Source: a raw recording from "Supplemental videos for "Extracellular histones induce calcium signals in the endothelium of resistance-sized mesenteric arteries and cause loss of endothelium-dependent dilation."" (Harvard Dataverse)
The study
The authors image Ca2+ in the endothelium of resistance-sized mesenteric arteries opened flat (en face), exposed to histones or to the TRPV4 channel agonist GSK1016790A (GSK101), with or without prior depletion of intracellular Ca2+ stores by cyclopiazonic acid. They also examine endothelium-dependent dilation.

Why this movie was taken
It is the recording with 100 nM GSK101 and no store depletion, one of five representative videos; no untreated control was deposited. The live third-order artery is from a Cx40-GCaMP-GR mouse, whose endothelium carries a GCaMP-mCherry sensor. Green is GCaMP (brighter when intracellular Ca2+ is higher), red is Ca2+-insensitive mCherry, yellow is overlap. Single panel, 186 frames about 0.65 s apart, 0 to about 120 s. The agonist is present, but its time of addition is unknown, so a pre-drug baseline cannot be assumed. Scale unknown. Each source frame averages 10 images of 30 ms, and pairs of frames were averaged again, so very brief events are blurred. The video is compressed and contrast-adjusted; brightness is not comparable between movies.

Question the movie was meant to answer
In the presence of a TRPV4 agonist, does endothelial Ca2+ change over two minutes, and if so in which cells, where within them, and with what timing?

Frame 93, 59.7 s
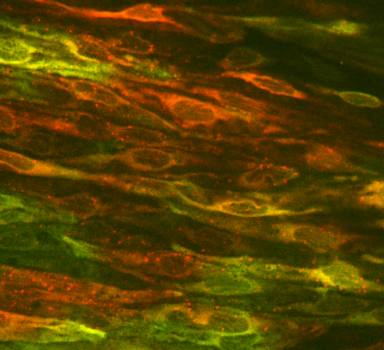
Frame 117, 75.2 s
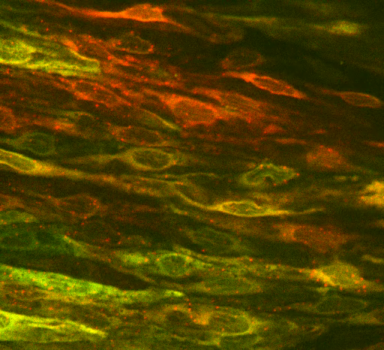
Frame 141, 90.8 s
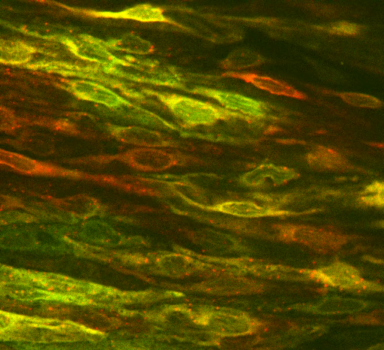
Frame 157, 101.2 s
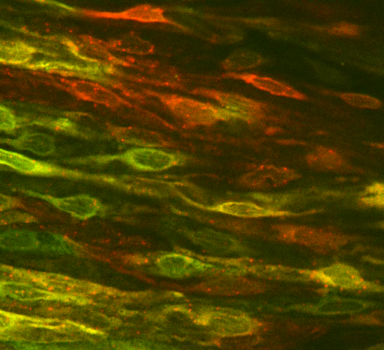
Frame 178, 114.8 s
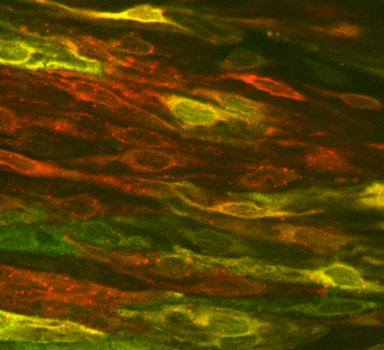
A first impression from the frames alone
Two apparently non-adjacent endothelial cells fire in step, the indented-nucleus cell about 1-3 s after the tapered cell, for five cycles. The tapered cell fires at about 47, 60, 72, 85.5 and 100.4 s. The indented-nucleus cell fires at about 49.3, 62, 72.6, 88-89 and 102.8 s. The lag stays at roughly 1-3 s while the shared interval drifts between about 11 and 16 s. On this pattern the next indented-cell spike would fall at about 120-121 s, so its silence at the end may not be a lost rhythm. The notes treated these as separate rhythms. Known biology allows gap-junction spread or electrical coupling that alters Ca2+ entry. A hidden relay through dim, poorly labelled cells or a shared driver is inference, as is chance similarity of two refilling clocks.

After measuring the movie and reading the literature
Two separated artery cells flash close in time
Two separated artery-lining cells flash with calcium within three seconds of each other five times, but no visible wave clearly joins them; each is lit by its own neighbours, and five cycles cannot settle whether the match is chance or a weak hidden link.

Tests first. Gap-junction block, ablation and a longer record cannot be run on this file. Of the tests that could be run, one set came out partly against my reading: allowing for the pair having been picked among 51 distant pairs, its lag scatter has p = 0.034, its largest lag p = 0.10, and pairs at least 90 px apart coincide more than shuffled trains (p = 0.015), though not at 150 px or more (p = 0.35). Chance alone is therefore not established.

Under a TRPV4 agonist, many cells in this artery lining fire repeated whole-cell Ca2+ spikes. The two cells are about 125 px apart. The tapered cell fires at 47.6, 60.2, 72.5, 86.0 and 100.8 s, the indented cell at 48.9, 61.9, 72.4, 88.9 and 102.7 s. They agree within 3 s in 5 of 5 cycles, but the indented cell is clearly later in only 4 of 5; in one they brighten in the same frame. A tapered spike at 33.4 s has no sharp partner, and the last one is cut off by the end of the movie.

Does a wave pass from one to the other? Following any continuous rising front, by any route, joins the pair in 0 of 5 cycles at the three stricter thresholds and 1 of 5 at the most lenient. The same test joins known neighbours in 15 of 15 cases at the two lower thresholds. The front enters the indented cell from the side away from the tapered cell in 3 of 5 cycles and from the tapered cell's side in 2 of 5; synthetic sweeps confirm that the method reads direction correctly. A right-hand neighbour fires within a second of it in 4 of 5 cycles. In cycles 1 and 2 the cells on the line between rise too late to relay; in cycle 5 one rises in a suitable order. Cells too dim to measure are untested.

So what is seen is separate local waves feeding two cells with similar intervals. Why the intervals match, and whether weak coupling adds to it, is untested. The claim covers this one pair in one movie.

Frame averaging (0.65 s) blurs lags below a frame, so the simultaneous cycle has no readable order; compression and resizing cannot make 2-fold green rises with flat red. Excerpting matters more: two minutes give five cycles, and the chosen window leaves out the unpartnered spike at 33.4 s.

The nearest paper opened, PMC6692577, already reports GSK1016790A-evoked waves within and between mesenteric endothelial cells. Only this pair's match is left as new, and it is not shown to be a link. The source paper could not be read.

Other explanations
1. Shared driver or weak electrical coupling pulling nearby wave domains together: about 18%. For: selection-corrected p = 0.034 and the excess among pairs at least 90 px apart; population activity peaks near 62, 86-91 and 101 s. Against: no excess at 150 px or more; the peaks are themselves made of sequential waves.
2. Hidden relay through dim cells or a long process: about 10%. For: shortcut links to nonlocal cells are published; lenient-threshold link in 1 of 5 cycles; cycle 5 order. Against: entry from the far side in 3 of 5 cycles, lag -0.1 to +2.9 s. Cells too dim to cross the threshold remain untested.
3. Artefact of motion, focus, splice or bleed-through: about 2%. Red is flat through the spikes and drift is below 1.5 px.

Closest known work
Nearest: PMC6692577 (opened). GSK1016790A (20 nM) on intact mesenteric artery endothelium gives local events, slow rises, then large Ca2+ waves within and between cells at about 5-15 um/s, about 0.05 Hz, heterogeneous between cells, one wave shown crossing four cells; reduced by CPA and abolished between cells by IP3R blockers. Same: agonist, tissue, intercellular waves, repeated firing (about 0.075 Hz here). Differs: dye, dose, no named distant pair. Left as new: only the five-cycle match of two separated cells, which is not shown to be a link.
PMC9170162 (opened, passages): ACh- and histamine-evoked Ca2+ correlations form scattered clusters, stronger at short distance, with apparent shortcuts to nonlocal cells, tested against scrambled traces. Differs: agonists, about 1,000 cells, long records.
PMC12243451 (opened, passages): IP3-driven cell-to-cell spread, said not to depend significantly on Ca2+ or IP3 diffusion through gap junctions. Differs: IP3 photolysis.
PMC7139994 (opened, passages): mouse carotid TRPV4 ablation; background on GSK-evoked waves.
PMC12621180 (not opened, abstract only): network analysis in arteries and veins.

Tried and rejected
A check failed on syntax and was rerun as a check. The whole-record shift null for block coincidence is biased because few cells fire in the first 30 s; a null confined to 35-120 s replaced it. Even so, block coincidence stayed slightly above chance at all ranges (0.27-0.28 vs 0.23 beyond 120 px), and only 3 of 208 far blocks lock to the tapered cell in 5 of 5 cycles, all on or beside the indented cell. Tapered-cell plane fits at 33.4 and 100.8 s are poor (R2 0.19, 0.32) and were not used. The adjacent cell (240,285) has a looser lag SD to the tapered cell (2.1 s), so lag SD does not separate neighbours from non-neighbours with so few cycles. The claim in my first draft that the match is no tighter than chance was dropped after a check.

